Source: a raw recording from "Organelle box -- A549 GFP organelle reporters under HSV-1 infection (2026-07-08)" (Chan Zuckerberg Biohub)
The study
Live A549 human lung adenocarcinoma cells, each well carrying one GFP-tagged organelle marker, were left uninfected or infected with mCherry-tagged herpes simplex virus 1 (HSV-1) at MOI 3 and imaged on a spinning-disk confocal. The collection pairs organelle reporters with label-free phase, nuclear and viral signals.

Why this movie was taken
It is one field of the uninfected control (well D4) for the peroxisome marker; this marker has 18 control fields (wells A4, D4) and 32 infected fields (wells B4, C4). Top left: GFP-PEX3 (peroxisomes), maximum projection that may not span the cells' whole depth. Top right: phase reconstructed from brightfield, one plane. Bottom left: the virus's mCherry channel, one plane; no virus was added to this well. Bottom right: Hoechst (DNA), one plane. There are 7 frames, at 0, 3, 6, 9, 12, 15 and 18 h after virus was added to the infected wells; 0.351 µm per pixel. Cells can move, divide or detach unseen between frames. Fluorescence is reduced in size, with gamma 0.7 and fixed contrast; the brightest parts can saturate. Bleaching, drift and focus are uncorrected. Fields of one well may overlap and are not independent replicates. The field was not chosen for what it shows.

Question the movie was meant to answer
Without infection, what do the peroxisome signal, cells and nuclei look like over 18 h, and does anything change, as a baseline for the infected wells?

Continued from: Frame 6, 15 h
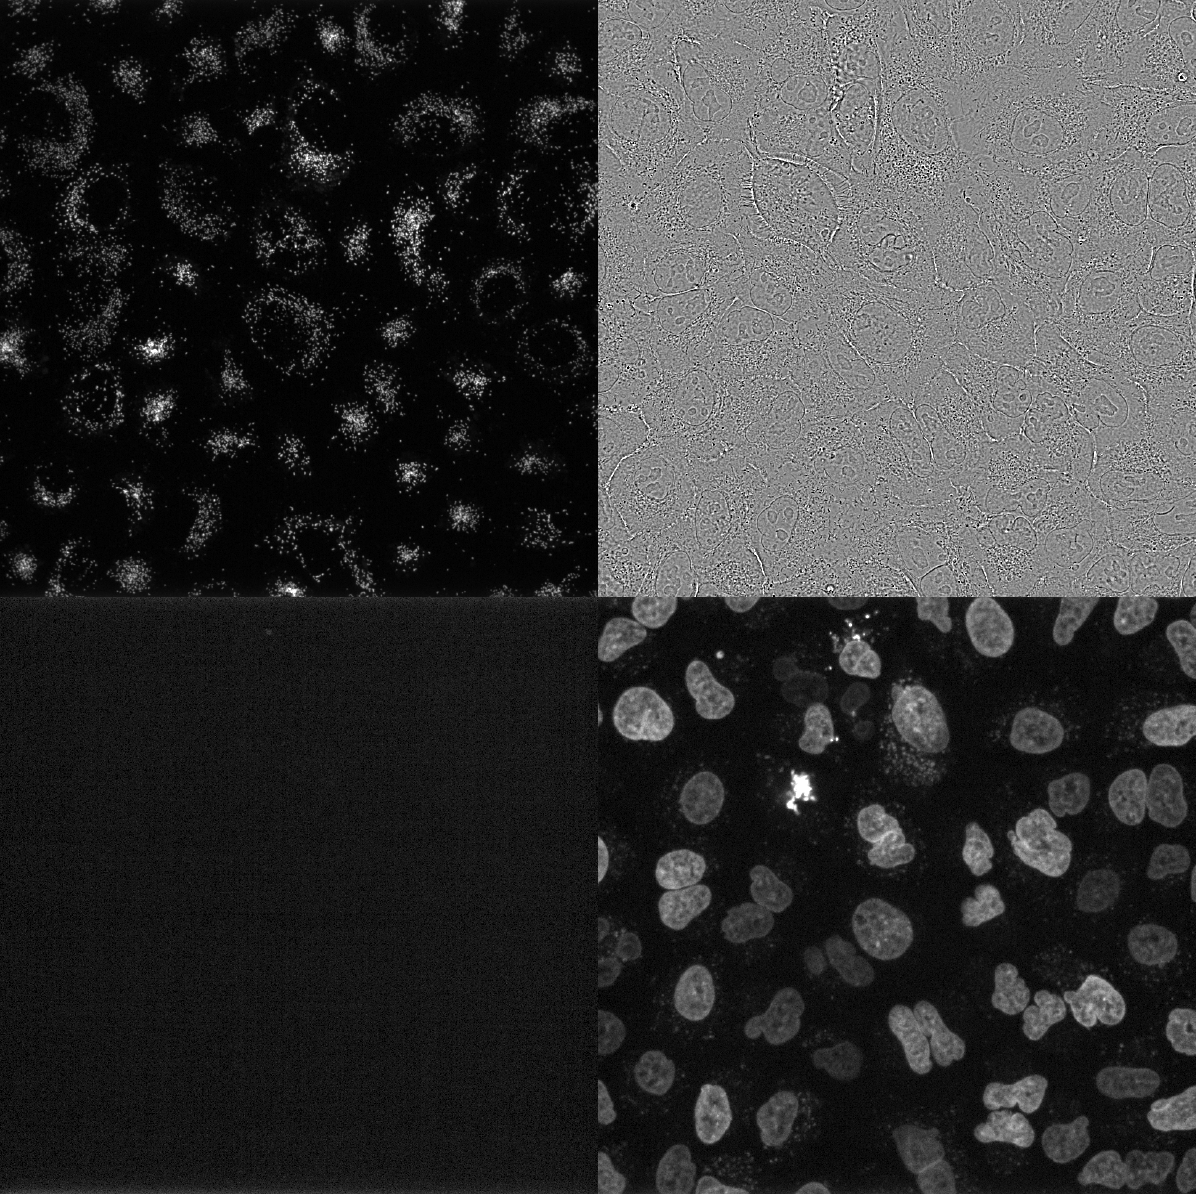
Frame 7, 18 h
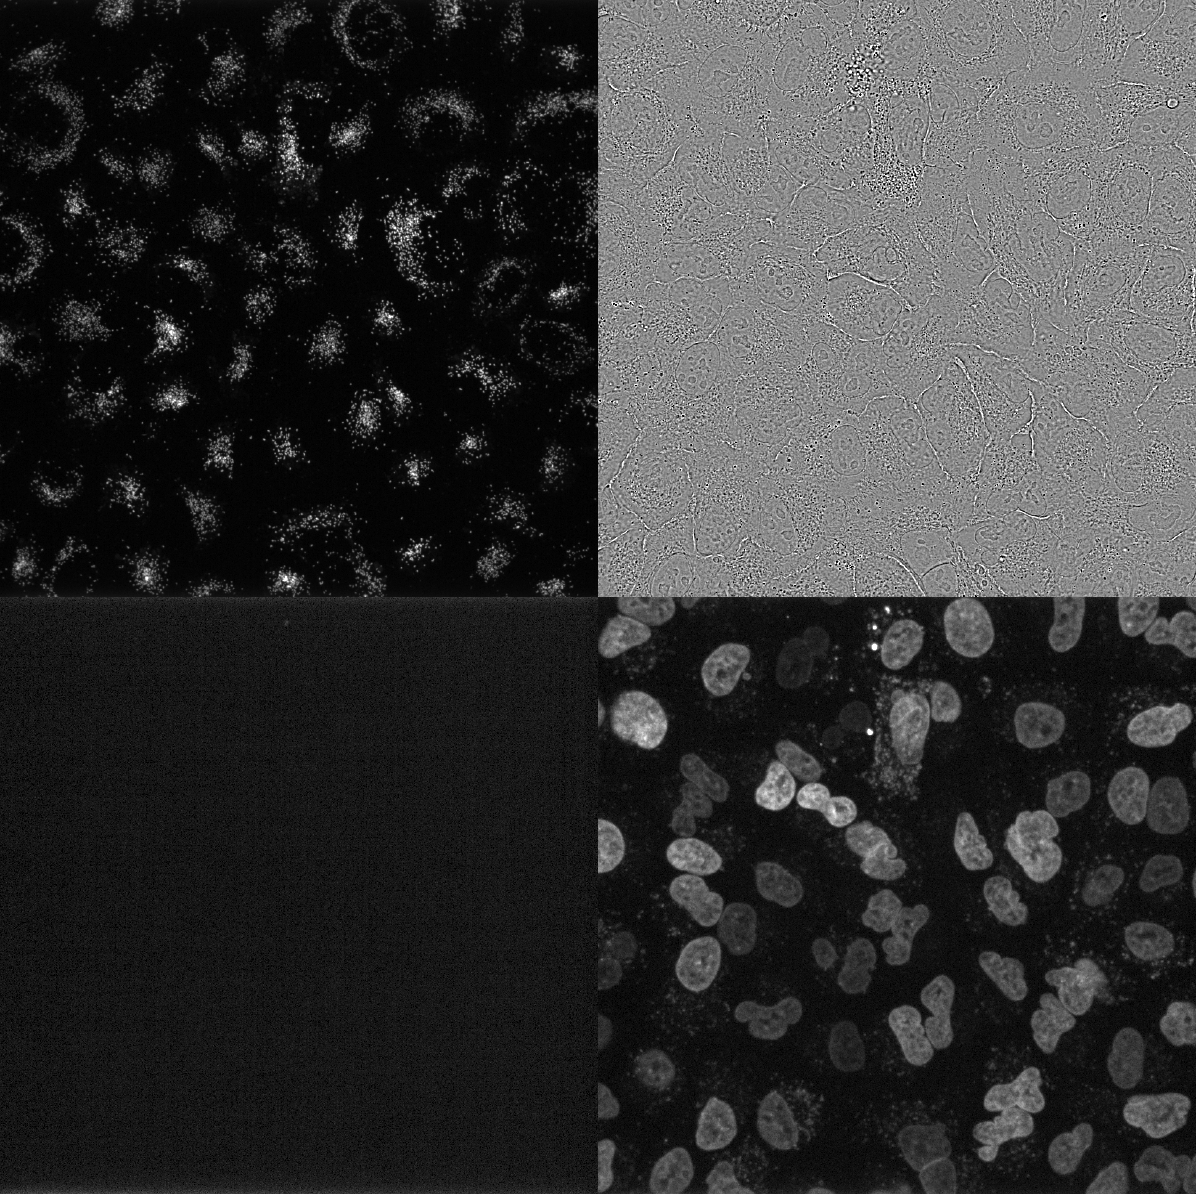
The uninfected cells finish this round of division, and their peroxisomes again regroup. The condensed chromosome mass at 15 h has probably become a bean-shaped nucleus and a dumbbell-shaped one, both still bright and compact. Their Hoechst totals differ by only about a tenth in this plane, so grossly uneven chromosome separation is unlikely and constricted reassembly fits the dumbbell better. A large oval nucleus ringed by peroxisomes has become two lobed nuclei with a compact group on either side, which supports my early-G1 reading. An arc-bearing neighbour has probably divided the same way. Some recent daughters have moved apart and become smoother, while others stay lobed, so rounding after mitosis is variable.

The speckled cell's nucleus has narrowed beside a new one that has its own compact peroxisome group. The old nucleus keeps most of its Hoechst signal and the new one holds only about half as much, so an equal division is unlikely and a neighbour moving in more probable.

Over 18 h, cells proliferate and crowd, many new nuclei are lobed, and the lobed share stays at roughly a quarter to a third. Peroxisomes stay punctate and regroup after division, but across the field their layout does not shift overall from rings to one-sided groups. There is no mCherry expression. Infected wells should be judged against this cell-cycle-linked change, in unsynchronised cells.

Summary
In these uninfected A549 cells, peroxisomes keep to separate GFP-PEX3 puncta whose layout follows the cell's shape and division. Microtubule motors probably set that layout, though neither motors nor microtubules are labelled. At 0 h rings and compact clusters coexist; by 3 h some gaps have closed, some nuclei have broadened and one cell has rounded, probably around a mitotic plate. Its daughters appear by 6 h, each with its own peroxisomes, so existing organelles are shared out. At 9 and 15 h, rounded cells held by retraction fibres contain condensed chromosomes and dispersed peroxisomes. One probable late-anaphase or telophase cell at 9 h instead holds many in two clumps between its separating DNA masses. By 18 h the layer is more crowded, with roughly 45 nuclei at 0 h and 65 at 18 h, edges included, though migration and lobing make this inexact. Many recent daughters hold compact groups, while other cells keep rings or arcs. Some tight clusters beside lobed nuclei persist for hours, so they do not simply mark recent division.

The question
This field answers the question clearly as a description, but only partly as a baseline. Peroxisomes stay punctate at every time, with no visible network or generalised loss; resolved puncta rise from about 2,070 to 2,820, roughly in step with the cells. Their layout changes from cell to cell, including in cells with intact nuclei (6 to 9 h). Across the field, however, peroxisomes do not become more one-sided around nuclei, and their spread per cell stays near 8 to 9 µm. About a quarter to a third of nuclei are lobed throughout, so lobing alone cannot indicate HSV-1. The mCherry channel stays at background, with only faint specks at 12, 15 and 18 h, probably autofluorescent debris; in one infected field the same channel rises about fivefold by 15 h. Three other control fields also gain nuclei, keep puncta and stay mCherry-negative, but their density and lobing differ. Peroxisome signal dims in all four controls; bleaching, focus and dilution by division prevent judging PEX3 amount. Intervals of 3 h cannot time mitosis.

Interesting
1. Some lobed nuclei persist around peroxisome clusters. A dim nucleus keeps its lobes around one tight cluster from 0 h until it nears the field's edge, as if moulded around the centrosome. The association is clear; the cause is a guess, though microtubules are needed for nuclear hypersegmentation in neutrophils (PMC8019731). Label centrosomes and lamins, then inhibit dynein and see whether clusters and lobes relax.

2. Cytoplasmic Hoechst specks multiply, most clearly from 12 h, by roughly three- to sevenfold above noise in all four control fields. Dye in lysosomes, mitochondrial DNA, taken-up debris or mycoplasma could explain them. I am fairly sure of the increase, not its source. LysoTracker, anti-DNA staining, mycoplasma PCR and unstained wells would separate these.

3. Many daughter nuclei are lobed, and a few smooth out within hours. Chromosome missegregation, slow nuclear expansion, or Hoechst and light stress could contribute; a related dye, SiR-Hoechst, impairs chromosome segregation in a light-dependent way (PMC10509460). The pattern is moderately clear. Image H2B-labelled cells every few minutes, with and without Hoechst, at several light doses, and track peroxisomes in the same lineages.

